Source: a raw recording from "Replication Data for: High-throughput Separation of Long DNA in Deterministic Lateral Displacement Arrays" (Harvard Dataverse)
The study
The authors drive purified, stained DNA of several lengths by pressure through deterministic lateral displacement arrays, in which rows of micropillars are slightly shifted so that objects above a critical size may be moved sideways. They record where DNA sits across the channel at inlet and outlet, varying length, concentration and flow speed.

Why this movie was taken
It is one of many recordings in a series over pressure and concentration, not chosen for any event. It shows the array outlet with phage lambda DNA (48.5 kbp) at 117 µg/mL, 100 mbar, mean speed in the gaps about 1400 µm/s, in 5x TE with 3% beta-mercaptoethanol and Pluronic, 22 C. No cells. Grey is widefield fluorescence of YOYO-stained DNA; pillars are unstained (pitch about 18 µm, gaps 2.8 µm, row shift 1/50). Sample enters along one side beside DNA-free buffer; flow is inferred to run bottom to top. 10x, 1.6 µm/pixel; 220 consecutive frames, 101.7 ms apart, 100 ms exposure, 18.82 to 41.10 s of a 60 s recording. Flow start is unknown. Moving DNA is motion-blurred, and apparent pattern motion can be aliased. Light smoothing, fixed contrast, gamma 0.7.

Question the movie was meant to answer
How is the DNA distributed across the array width at the outlet under these conditions, and does that distribution change over time?
---

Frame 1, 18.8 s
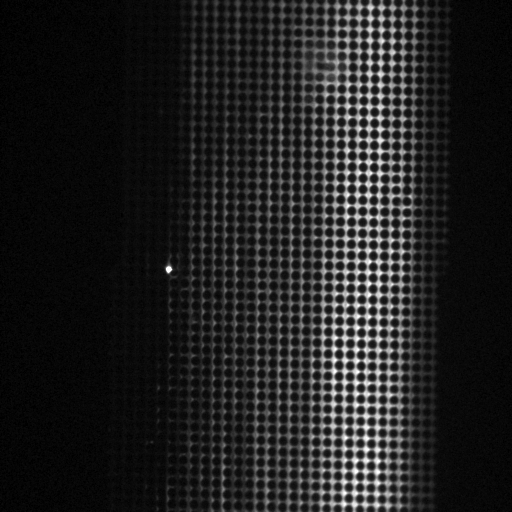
The system is a crowded solution of lambda DNA, long flexible molecules being pushed through a forest of pillars. A relaxed lambda coil is a little over 1 µm across, and its stretched backbone exceeds the pillar pitch. From known array rules I estimate a critical size near 0.6 µm here, so coils could be bumped sideways row after row, whereas smaller or strongly stretched, deformable molecules might follow the flow. In a related study 400 µg/mL was about four times the overlap concentration (PMC10893274), so at 117 µg/mL the coils should just overlap, and probably hinder one another and make the fluid viscoelastic. The side walls step by one pillar within the view. Relative to this channel the pillar columns lean away from the nearer wall, so bumping would carry DNA toward the far wall.

At present DNA is already passing through most of the array width, but unevenly. YOYO signal is strongest in a broad off-centre band, falls over a few lanes toward the nearer wall, and declines more gradually the other way, leaving the lanes by the far wall almost DNA-free. The DNA is therefore neither uniformly mixed nor confined to one sharp stream. Each molecule crosses several pillars per exposure, so this shows time-averaged density, not conformation. One intense spot near the sparse edge is possibly a trapped DNA aggregate. Without the inlet profile, this frame alone cannot establish sideways displacement.

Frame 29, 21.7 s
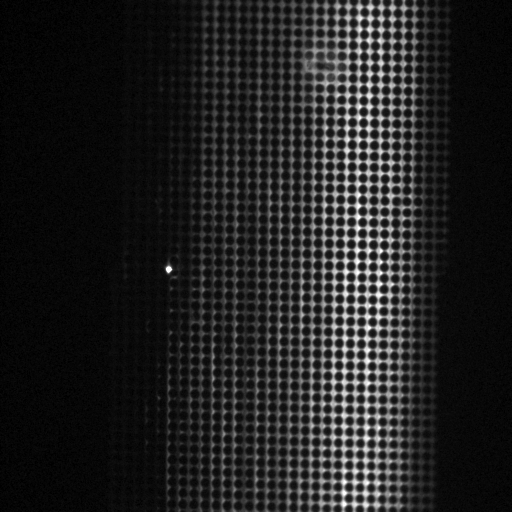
The outlet distribution is holding on average while the DNA that makes it up is replaced. From the pillar geometry I estimate a mean speed of roughly 0.5 mm/s through the open space, so these 3 s are probably enough to renew most of the DNA in view. Even so, the dense off-centre band, its thinning toward the near wall and the nearly DNA-free far lanes keep their places. This suggests that supply from upstream and transport through the array are roughly balanced, although it does not show how far DNA was displaced.

The stream is not perfectly even. Denser patches appear and fade within the band. At the sparse edge, the two outermost faint lanes begin to fill at the inlet end from about 21 s, gaining roughly 50–60%, while near the outlet they have hardly changed and the next lane inward has thinned. The edge is therefore being altered from upstream. Passing pockets of uneven concentration could explain this, and so could elastic instability of overlapping coils. The intense spot has stayed at the same pillar, which strengthens the trapped-aggregate reading. The diffuse patch near the outlet also stays put, and lies at the same place in a companion recording at 500 mbar, so it is a fixed feature of the chip or optics, not passing DNA.

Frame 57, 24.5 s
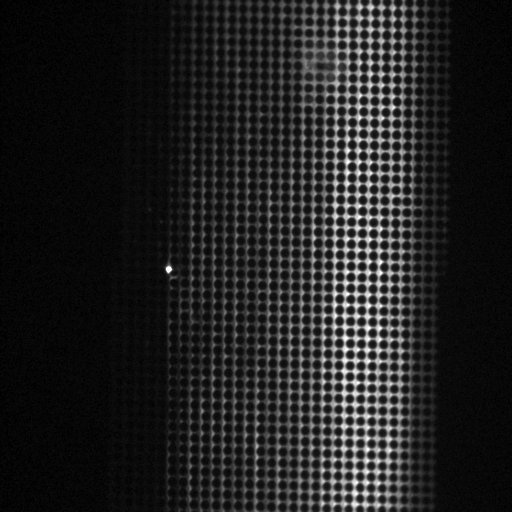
The DNA stream keeps its average place across the outlet, but DNA has spread into the two outermost lanes of its sparse edge. These lanes began to fill at the inlet end around 21 s, gained near the outlet from about 22.8 s, and hold roughly 50% more DNA there than at 21.7 s, although they remain faint. The delay between the two ends corresponds to about 0.3 mm/s, so the spread was carried in from upstream along the lanes. It arrives as successive streaks, not one smooth step. The dense band's flank facing the sparse side and the dim lanes by the near wall stay within about a lane.

Diffusion is too slow to explain this spread. A free lambda coil diffuses at about 0.5 µm²/s, so crossing one 18 µm lane would take minutes. The flow or the upstream supply must be shifting the edge. At these gap speeds, I estimate that coils are deformed much faster than they can relax, so elastic fluctuations are plausible, but uneven supply fits equally well. The intense spot remains lodged at its pillar.

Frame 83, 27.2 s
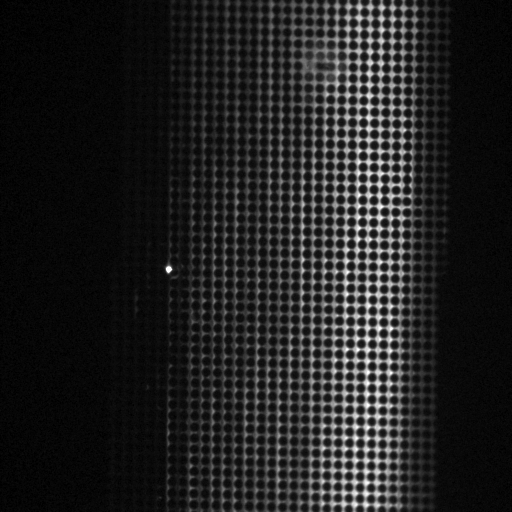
The nearly DNA-free lanes now show the array displacing DNA sideways. A faint object, probably a single DNA molecule or small clump, crosses the view between 24.9 and 26.5 s at a steady 0.48 mm/s, and another follows from 26.4 s at about 0.43 mm/s. Its motion-blur length gives a similar speed, so aliasing is unlikely, and the inferred flow direction is supported.

Over about 40 rows the first object keeps exactly to its pillar column. The channel walls step one pillar toward the near wall every 50 rows, and fluid must on average follow them, so an object carried by the fluid would have moved about 0.8 lane relative to the columns. It does not, so it is being bumped by the pillars, away from the near wall and toward the sparse side.

The crowded stream is less steady. DNA thins by about 10–20% in the lanes along the dense band's sparse-side flank, first at the inlet end from about 24.5 s and through mid-view by 27.2 s, so the band is narrower there by about a lane. Either interacting coils or uneven supply could do this. The near-wall lanes stay put and the intense spot remains lodged.

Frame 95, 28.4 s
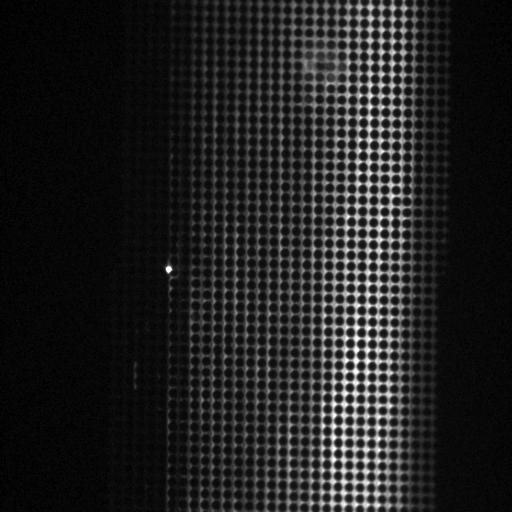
The dense DNA stream is redistributing locally, while its overall place across the outlet holds. The thinned flank noted at 27.2 s has moved on toward the outlet, where those lanes now carry least DNA. Behind it, in the inlet-side half, DNA crowds back: the densest lanes lie one or two lanes nearer the sparse side, and the flank there looks sharper. This fuller section appears at the inlet end around 27.8 s and extends toward mid-view by 28.4 s. It exceeds the average only slightly, so much of its contrast comes from the thin stretch ahead. That order suggests a change delivered from upstream, either uneven concentration or a lateral swing of the stream, which coil interactions could cause. Near the outlet, DNA has thinned again in the outermost lane of the sparse edge.

The dilute lanes stay steady by comparison. The object seen at 27.2 s travels on toward the outlet, and another enters around 28.0 s in the same lane. They move at about 0.43 and 0.49 mm/s, so the flow there has not visibly faltered. The intense spot remains lodged.

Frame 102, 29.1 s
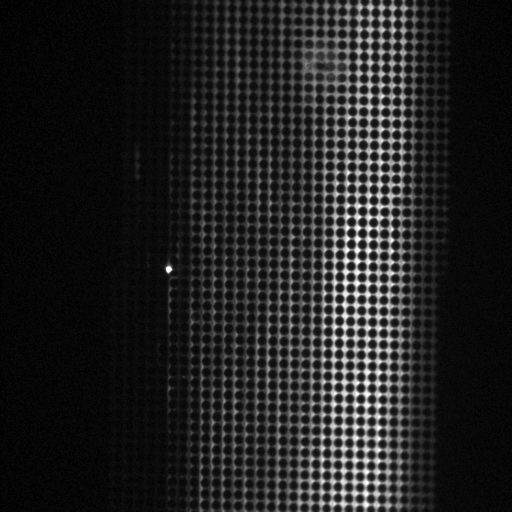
The dense DNA's local shift is moving toward the outlet. The crowded patch, which reached mid-view at 28.4 s, now extends past it by roughly 10 rows. At the inlet end the crest has moved back toward the near wall, and the flank has softened because DNA is entering the lanes just outside it, up by about a fifth. The disturbance therefore seems to pass through, as expected for a concentrated pocket or a brief lateral swing arriving from upstream, and does not resettle the stream.

Its blurred front advances at very roughly 0.25 mm/s, about half the speed of the dilute object, which moves at a steady 0.49 mm/s. Overlapping coils make the fluid more viscous, so DNA-rich lanes probably do flow more slowly under the same pressure drop. However, changes in the patch's shape could mimic this lag.

Like the first object, this one keeps to its pillar column as it advances. That repeats the sideways bumping seen earlier, toward the sparse side relative to the stepped channel walls. The intense spot remains lodged.

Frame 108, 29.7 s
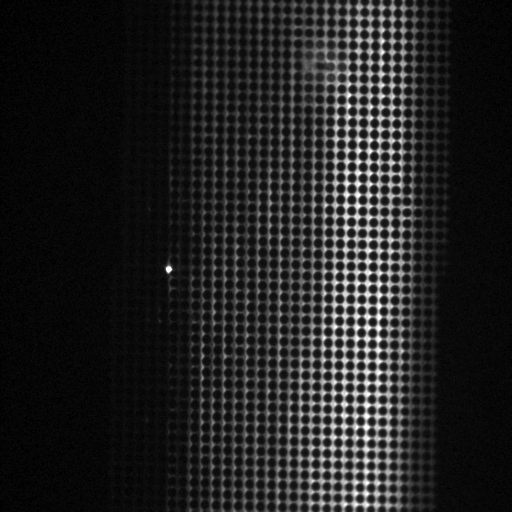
The crowded disturbance in the DNA stream keeps travelling toward the outlet instead of resettling the band. The sharp-flanked dense patch, which at 29.1 s ended a little past mid-view, now reaches roughly 10 rows farther downstream. Its diffuse front has moved at about 0.3 mm/s, close to my earlier estimate. Behind it, near the inlet end, the flank facing the sparse side becomes more graded because DNA keeps filling two or three lanes just outside the core, which hold about half as much again as at 28.4 s.

In the dilute lanes, the isolated DNA object advances evenly at about 0.5 mm/s until it leaves the view after 29.5 s, so the slower progress of the patch does not come from a general drop in flow. Extra viscosity from overlapping coils remains a plausible cause, but the front is too blurred to settle it.

DNA in the outermost sparse lane has thinned at the inlet end and just upstream of the lodged spot, so the earlier outward spread is receding, while the bulk distribution across the outlet holds. The spot itself has not moved, and nothing shows it capturing the passing DNA.

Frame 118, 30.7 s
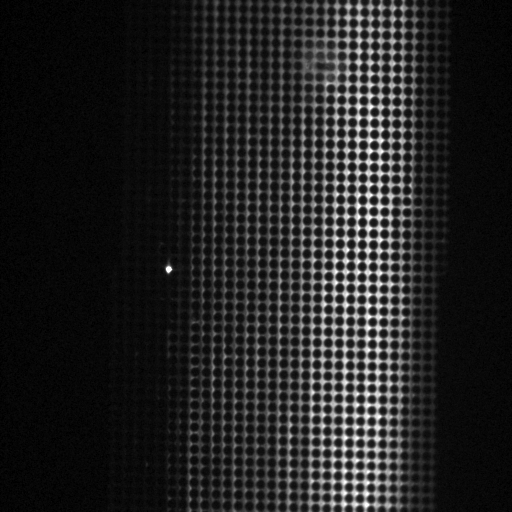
The DNA stream is broadening toward its sparse side through the middle of the array. At 29.7 s, the dense DNA ended abruptly at its sparse-side flank through mid-view. That abrupt flank now gives way to a gradual decline, because the two lanes just outside the core gain roughly 25–30% while the core itself changes little. The crowding is therefore spreading outward, not simply clearing. The gain began at the inlet end and has travelled toward the outlet along those lanes, covering very roughly 15 rows in under a second, or 0.3–0.4 mm/s. Its arrival in order along the array supports a passing disturbance delivered from upstream. It still cannot separate a wider supply of DNA from a lateral swing.

Near the outlet, DNA has also withdrawn from about one lane at the sparse edge. The overall distribution persists: an off-centre dense band, a steeper decline to the near wall and nearly empty far lanes. The probable aggregate remains lodged.

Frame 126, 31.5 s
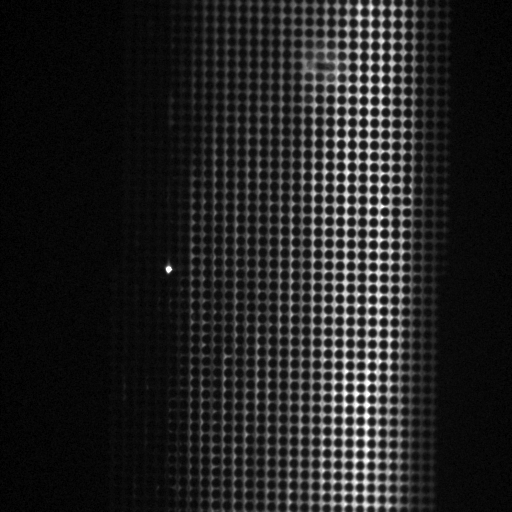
The broadened section of the DNA stream has reached the outlet while a new crowded core enters behind it, so the stream probably receives repeated disturbances. Near the outlet, the two lanes just outside the dense core now hold nearly half as much DNA again as at 29.7 s, the largest change in this interval. At the inlet end, the same lanes have thinned.

The new core appears there near 31.1 s, about 3 s after the previous crowded patch, and spreads about 6 rows toward the outlet by 31.5 s, very roughly 0.3 mm/s. It is narrow: DNA concentrates in three or four central lanes of the band, while the lanes on either side look somewhat thinner. A simple lateral swing would not thin both sides, so local crowding fits better here. Uneven supply or elastic flow fluctuations could each produce it.

At the sparse edge, DNA briefly refills one lane just downstream of the lodged aggregate's level, while the outermost lane continues to empty, again consistent with changes carried downstream. The overall off-centre distribution persists.

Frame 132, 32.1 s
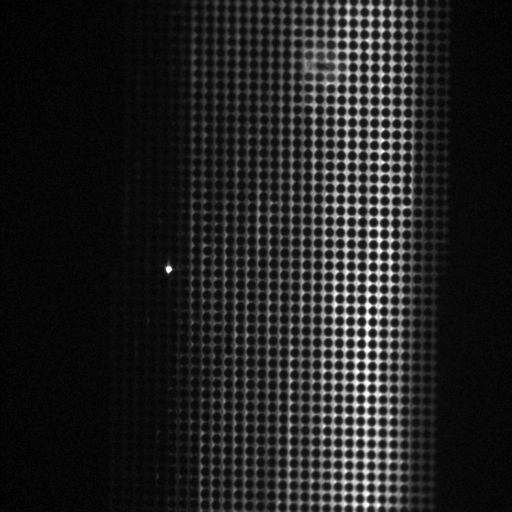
The second crowded DNA patch keeps advancing toward the outlet as a narrow core. Its most intense lanes, confined to the inlet-side third at 31.5 s, now reach roughly 5–7 rows farther, and DNA on the sparse-side flank stays comparatively thin. That is very roughly 0.2 mm/s, with a blurred front. The core lengthens without moving sideways by more than about a lane, which still fits local crowding better than a swing of the whole stream.

At the sparse edge, the outermost lane that filled from about 21 s has now emptied, first toward the inlet and now near the outlet too. That spread was therefore a passing episode of about 10 s.

In the dilute lanes, one faint object appears to cover only about six rows, near 0.2 mm/s, with a short blur. It may travel close to the floor or ceiling, or drag against pillars. A single slow object says little about the fluid around it, since others in these lanes crossed at 0.4–0.5 mm/s, but it shows that DNA can lag for reasons other than crowding. The aggregate remains lodged.

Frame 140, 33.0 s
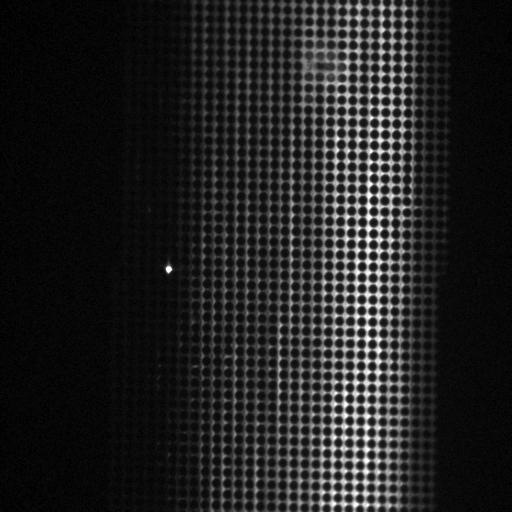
The second crowded DNA patch is still advancing as a narrow core, while the stream behind it broadens. The core's intense lanes, which faded near mid-view at 32.1 s, now reach roughly 7 rows farther toward the outlet, about 0.15 mm/s for a blurred, possibly aliased front. At the inlet end, dense DNA has spread one or two lanes toward the sparse side, so the pure narrowing I described there has not lasted.

Farther toward the sparse side, a secondary step in DNA density lengthens toward the outlet, and its inlet-side part now lies one lane farther out. The pillars probably keep such steps sharp by dividing the flow into lanes that exchange little DNA. The outermost sparse edge instead withdraws by about one lane through mid-view, so the whole stream is not simply swinging sideways.

Probably the same slow object in the dilute lanes covers about 10 rows at 0.2 mm/s, without visible sideways displacement. The overall distribution holds, and the aggregate stays lodged.

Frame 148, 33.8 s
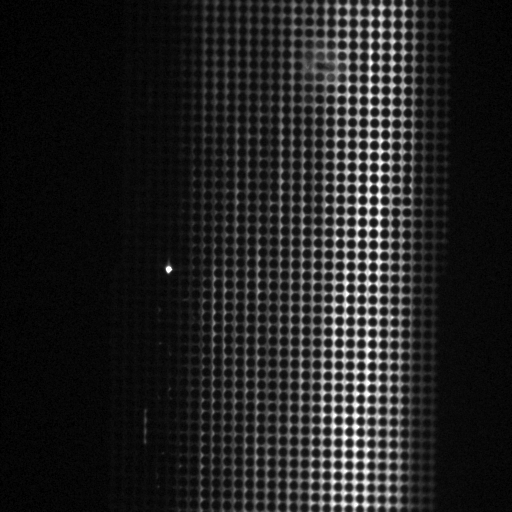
The crowded DNA stream is carrying its latest broadening toward the outlet, and lanes with different DNA content move it at different speeds. The dense band's widened sparse-side flank, which began well inside the inlet-side half at 33.0 s, now reaches to about mid-view, some 10 rows farther, or roughly 0.2 mm/s. A few lanes out, in less crowded DNA, the secondary density step advances steadily by about 19 rows along one lane, near 0.4 mm/s, before softening. Because its leading end can be followed from frame to frame, aliasing is unlikely here.

In the nearly DNA-free lanes, a new isolated DNA object enters at about 0.55 mm/s, and its motion blur gives a similar speed. Transport is thus slowest where coils are densest, which is what coil-overlap viscosity would produce under a shared pressure drop. The frames show the gradient but do not measure viscosity.

The step stays in its own lane as it travels, so DNA in this moderately filled part of the stream follows the pillar columns, as the isolated objects do. DNA withdraws by about one lane at the outlet end of the sparse edge. The overall distribution holds, and the aggregate stays lodged.

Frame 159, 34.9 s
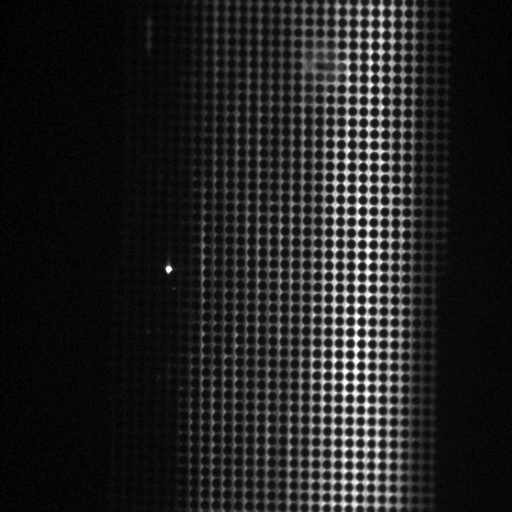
The DNA stream is still passing broadened sections downstream. The dense band's graded, widened sparse-side flank reached about mid-view at 33.8 s and now extends roughly 5–8 rows past it, again slower than the dilute lanes, though this blurred front could be misread. Through mid-view, the crest has moved about a lane toward the sparse side, and the secondary density step nearer the outlet has faded.

At the sparse edge, DNA has spread outward by one or two lanes at the inlet end, while withdrawing by about one near the outlet. An enriched outer lane extends downstream past the lodged aggregate's level at very roughly 0.4 mm/s. These opposite changes fit disturbances travelling along the array, not a simultaneous sideways swing.

The isolated DNA object crosses about 39 rows at a steady 0.56 mm/s, so the drive has not faltered. It keeps to its pillar column throughout, whereas fluid following the stepped walls would have shifted about 0.8 lane toward the dense side relative to the columns. This is full bumping, carrying the object away from the near wall. The overall distribution holds.

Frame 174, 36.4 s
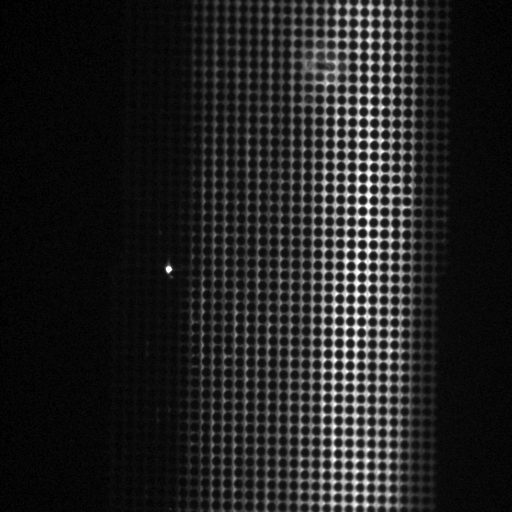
The DNA stream is passing its broadened section out of the view while another crowded section forms behind it. The dense band's wider sparse-side flank, which ended a little past mid-view at 34.9 s, now reaches the outlet end, where the band is one or two lanes wider. That is roughly 0.2 mm/s for a blurred front. In the inlet-side third, the flank has instead become more abrupt by 36.4 s, with the crest about one lane nearer the sparse side, much like the earlier patches. Disturbances therefore recur every few seconds, though not obviously at a fixed interval, so pulsed supply and elastic fluctuations both remain possible.

The sparse edge behaves similarly: the outward spread seen at the inlet end at 34.9 s now occupies mid-view and the outlet end, about one lane farther out there, while DNA has thinned again behind it. This implies roughly 0.4 mm/s, again faster than the crowded band and in keeping with slower flow where coils overlap. The average distribution holds, and the aggregate remains lodged.

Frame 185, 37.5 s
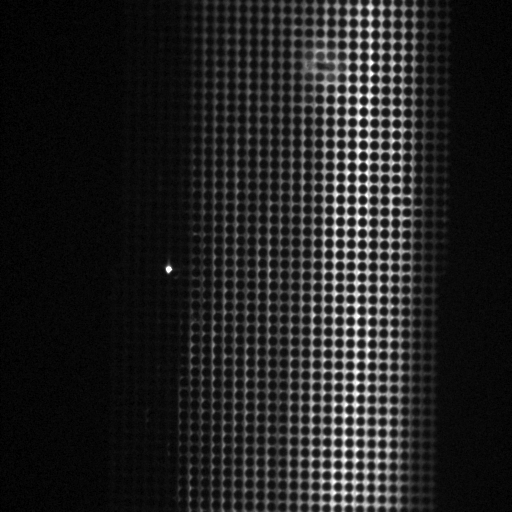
The third crowded section is moving through the array, and a more graded stream is already following it, as with the first patch. The abrupt sparse-side flank, confined to the inlet-side third at 36.4 s, reaches well into the outlet-side half by 37.5 s. Behind it, through the inlet-side half, the dense core has narrowed on its near-wall side and DNA declines more gradually toward the sparse side. The front covers roughly 12–15 rows, about 0.2–0.25 mm/s, though it is blurred. A repeated sequence of sharpening, then softening, suggests recurrent disturbances from upstream, but cannot separate uneven supply from elastic fluctuations of overlapping coils.

At the sparse edge, DNA fills one more lane toward the inlet end and withdraws from about one near the outlet. The newly filled lane lengthens by only about 10 rows, near 0.2 mm/s, although it carries little DNA. Crowding therefore cannot be the only brake; DNA at this thin edge may be dragging on pillars or travelling near the floor or ceiling. The slower dense band still fits coil-overlap viscosity. The average distribution persists, and the aggregate remains lodged.

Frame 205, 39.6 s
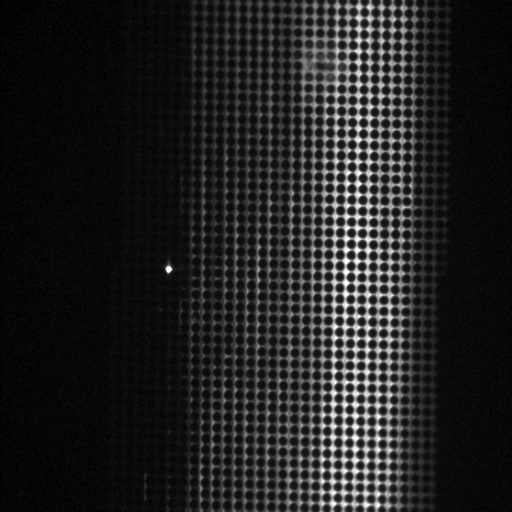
The DNA stream has cleared the third crowded section and is now carrying a fourth. Behind the third, the dense core stays narrow until about 38.6 s, with DNA declining gradually toward the sparse side. From 38.9 s, DNA crowds against that flank again. By 39.6 s it is abrupt through most of the inlet-side half, with the crest about one lane nearer the sparse side. This comes roughly 3 s after the third section, whereas earlier gaps were about 3 and 5 s, so the recurrence is irregular. That still fits either uneven supply or elastic fluctuations.

At the sparse edge, DNA leaves the lane filled near the inlet end at 37.5 s but faintly fills it farther downstream through mid-view, again as if carried along. A few lanes inward, a DNA-poor stretch, about a third below that lane's average, passes from the inlet end at 38.4 s to mid-view by 39.5 s without spilling into its neighbours. Such a gap within one lane points to uneven supply from upstream.

A curved signal at one pillar near the sparse edge, faintly present since the start, brightens around 38 s, probably as passing DNA snags there. A new isolated object enters the dilute lanes; its blur implies about 0.5 mm/s, so the drive holds. The average distribution and lodged aggregate persist.

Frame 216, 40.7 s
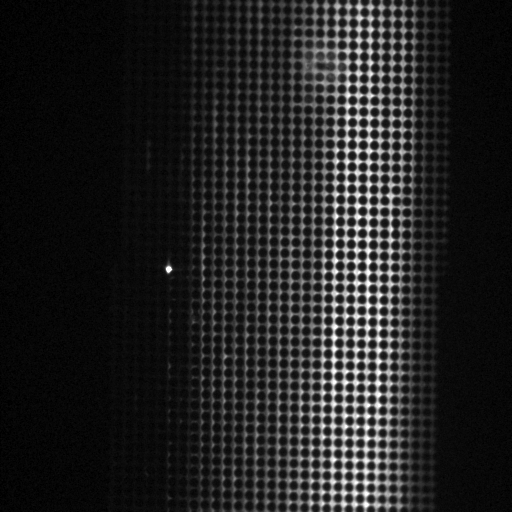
The DNA stream is carrying its fourth crowded section through most of the view, while its inlet end broadens again. The abrupt sparse-side flank, mainly in the inlet-side half at 39.6 s, now runs well past mid-view, very roughly 10 rows farther or 0.2 mm/s, with a blurred front as before. Behind it, dense DNA fills about one more lane toward the sparse side.

Beyond the sparse edge, DNA occupies a single outer lane leading toward the lodged aggregate, advancing at roughly 0.3 mm/s, while the next lane inward stays dimmer. The DNA-poor stretch seen at 39.6 s likewise reaches the outlet by about 40.2 s in its own lane. Such isolated filling and emptying fits thin streaks supplied from upstream and kept separate by the pillars, rather than outward diffusion. The aggregate shows no clear growth.

The isolated DNA object covers about 30 rows at a steady 0.49 mm/s, so the drive holds. It keeps to its pillar column, where fluid following the stepped walls would have shifted about 0.6 lane relative to the columns, so it too is bumped away from the near wall. The outlet distribution fluctuates locally around the same average place.

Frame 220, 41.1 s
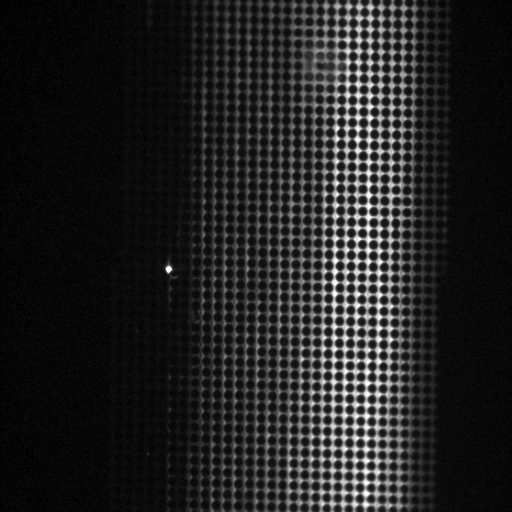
The DNA stream ends the recording much as it began, renewing itself in the same off-centre band while local crowding moves along it. The abrupt sparse-side flank of the fourth crowded section advances only about 3–4 rows toward the outlet, roughly 0.15–0.2 mm/s but close to frame-to-frame flicker. At the inlet end, moderately dense DNA fills about one more lane toward the sparse side.

In the dilute lanes, the isolated DNA object crosses about 12 rows at about 0.5 mm/s, still in its pillar column. A faint compact speck in the same lanes seems to creep only about two rows, probably by dragging on pillars. A weak curved signal comes and goes beside the lodged aggregate, possibly DNA deflected or briefly snagged there.

Over the 22 s, the bulk distribution keeps its place but its flanks fluctuate by a lane or two. The sparse edge has drawn in: the three outermost DNA-bearing lanes have carried roughly 30–60% less since about 31.5 s than before 29 s, while lanes on the dense band's sparse-side flank carry about 15% more. Uneven supply and elastic fluctuations of overlapping coils remain unseparated. Isolated objects are bumped within this view, but without the inlet profile the total displacement stays unknown.

